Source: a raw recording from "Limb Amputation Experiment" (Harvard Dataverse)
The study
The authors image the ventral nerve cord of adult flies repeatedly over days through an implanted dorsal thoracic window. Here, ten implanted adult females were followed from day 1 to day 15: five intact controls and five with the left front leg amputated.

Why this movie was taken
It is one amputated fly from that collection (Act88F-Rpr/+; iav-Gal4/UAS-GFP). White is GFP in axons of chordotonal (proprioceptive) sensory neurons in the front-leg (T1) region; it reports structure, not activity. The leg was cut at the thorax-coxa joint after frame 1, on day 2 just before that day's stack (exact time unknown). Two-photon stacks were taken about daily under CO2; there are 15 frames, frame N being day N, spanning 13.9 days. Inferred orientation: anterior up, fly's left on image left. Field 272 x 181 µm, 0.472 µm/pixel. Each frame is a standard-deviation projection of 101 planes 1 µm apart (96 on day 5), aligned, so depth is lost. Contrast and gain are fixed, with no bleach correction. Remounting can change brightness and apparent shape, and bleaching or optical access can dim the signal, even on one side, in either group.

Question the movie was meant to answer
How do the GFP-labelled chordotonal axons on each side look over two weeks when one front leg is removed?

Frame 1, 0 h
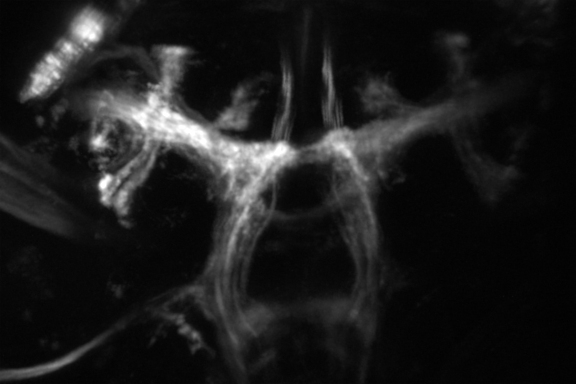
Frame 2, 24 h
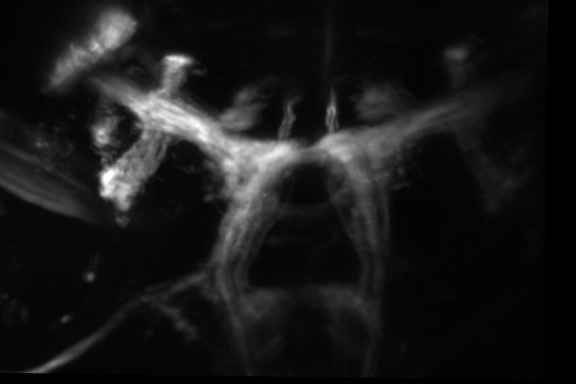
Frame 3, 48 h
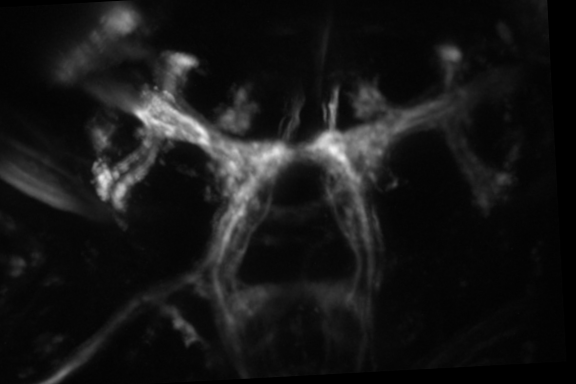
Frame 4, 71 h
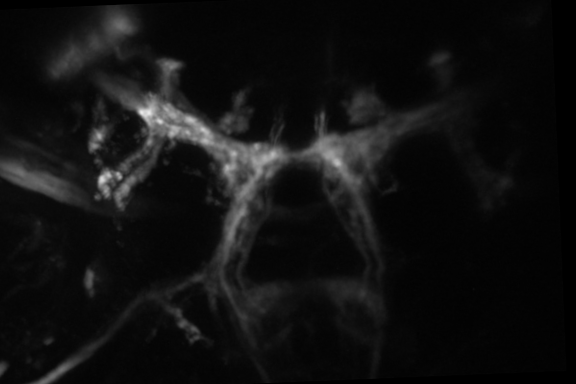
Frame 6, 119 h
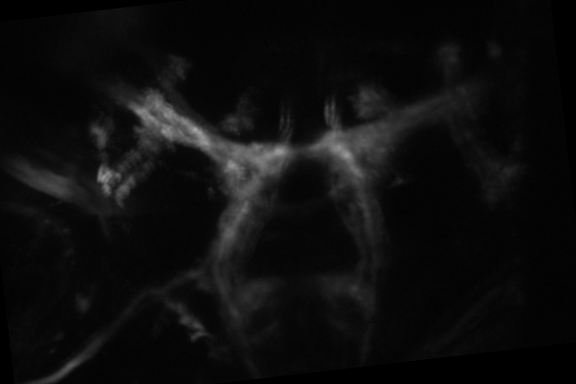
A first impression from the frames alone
The cut-side tuft goes from brighter than its partner to much dimmer. Seen: the left tuft is 2.3 times as bright as the right on day 1, about 0.6 times at 119 h and 0.3 times at the end. The notes record the left tuft staying brighter in two intact flies and falling in three other amputated flies. The two tufts lie close to the midline, so a uniform loss of view would not easily reverse them. Inference: this tuft is a terminal field supplied mostly by cut leg axons, with little input from uncut organs, which makes it the cleanest local readout of degeneration here.

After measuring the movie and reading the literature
Nerve-ending tuft fades after its leg is removed
In four of four flies that lost the left front leg, a small cluster of sensory nerve endings on the left of the nerve cord went from at least as bright as its right-hand twin to much dimmer within about three days, as expected if the cut fibres break down, while neither of two intact flies showed the reversal.

The reversal is real in the projected images. On each side of the front-leg neuromere a small tuft of GFP-labelled endings sits just in front of the commissure, lateral to the head-directed fascicles. In the main fly the left tuft is about twice as bright as the right on days 1-2, 0.55 times on day 5 and 0.19-0.28 times on days 11-15. Box position, clipping, drift and repeated frames do not account for it. Most of the change is left loss, to 5% of day 1, while the right keeps about half.

What is not tested comes first. There was no degeneration marker, no genetic block, no raw stack and no axon identification. The cause is inferred, and a standard-deviation projection could distort the size of the loss.

By day 5 the ratio had fallen below 1 in 4 of 4 cut flies and in 0 of 2 intact ones; it was 0.13-0.28 of its early value against 0.87 and 1.36. Relative to a medial patch on the same side, the tuft was at 0.26-0.50 in cut flies and 1.01-1.07 in intact ones. Day 5 was chosen after seeing the curves, I was not blind, and six flies cannot give a rank P below 0.13.

Several measurements count against a simple story. One of two intact flies later fell to 0.43 of its early ratio, and to 0.36 relative to the medial patch, inside the cut range. Day 4 is mixed: after local correction LR3 and LR2 had hardly changed. In LR4 part of the day-4 fall is the right tuft brightening, and LR1's late ratio bounces as both tufts dim. So the tuft is not plainly the 'cleanest' readout: it shows the largest loss in 4 of 4 cut flies but drifts more than the medial patch in intact ones.

Breakdown and clearance of cut front-leg endings remains the best explanation (about 90%). The frame just after the cut shows no consistent change, and loss follows over about three days. In a published front-leg injury, taste axons vanished from this neuropil by 48 h, in a Wld-S-sensitive and Draper-dependent way. Nothing here names the tuft's axons; published tracings describe leg subtypes and a neck input, but no match was made.

The source paper, PMC9411199, already reports loss of left T1 chordotonal terminals in these animals, significant from day 4, and says regions differ. Its figures were unavailable, so this tuft may be one of its regions. What remains is a modest detail: in four flies this tuft lost more than two neighbouring patches. The result is ordinary and expected.

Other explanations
1. One-sided bleaching or loss of optical access: about 6% as the main cause; likely a contributor. For: C4's late halving without a cut; right tufts dim too; organs are pushed to the right by the surgery, a possible reason for the left looking brighter at the start (inferred). Against: on day 5, 4 of 4 cut flies lost tuft signal relative to nearby same-side tissue and 0 of 2 intact flies did.

2. Projection, depth or registration: about 2%. A standard-deviation projection is not a sum: overlying signal and depth coverage alter it, and a tuft leaving the stack would dim. Not testable without raw stacks; day 5 of the main movie also has 96 rather than 101 planes. Against: the right tuft and neighbours stay visible, the change lasts to day 15, and it recurs in 4 of 4 cut flies. Registered boxes, jitter and a second brightness measure agree.

3. GFP lost from cut axons that remain in place: about 5% as the main cause; not excluded. Against: lumpy look by eye and the authors' fixed tissue showing degraded innervation, though that rests on the same GFP.

4. Tuft supplied mainly by uncut organs: about 2%. Against: by days 11-15 the left tuft is at 0.01-0.12 of day 1 in 4 of 4 cut flies. A small uncut supply could make the residue.

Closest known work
Nearest: PMC9411199 (opened, passages; the source paper): same flies and same loss of left T1 chordotonal terminals after the cut. What is left: a left/right ratio for this particular tuft, and its larger loss than two neighbouring patches, in 4 flies.

PMC5565368 (opened, passages): cutting a front leg removes Gr22c taste-axon GFP from that side of the prothoracic neuropil by 48 h; Wld-S blocks fragmentation and Draper is needed for clearance. Same kind of lesion and a similar time scale; other sensory class, fixed tissue.

PMC12048489 (opened, passages): front-leg femoral chordotonal axons traced in FANC, with ascending club axons and a separate neck chordotonal input. No injury in the passages read; the tuft is not named there.

PMC8665017 (opened, passages): iav-Gal4 labels femoral chordotonal axons; club targets lie medially. No injury follow-up in the passages read.

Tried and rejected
Unregistered boxes: dropped because C4's field drifts up to 11 px; registered boxes used, and C4's late fall survived registration, so it is kept as evidence against. Head-directed fascicles as an internal control: thin, mobile, ratio erratic in intact and cut flies. Lateral lobe: right partner near background, giving negative or huge ratios. Neighbour-corrected ratio late (days 11-15): does not separate the groups because of C4; on day 5 it does. Day 5 was picked after seeing the time courses, so it is not a pre-planned test. The paper's own ROIs could not be recovered.

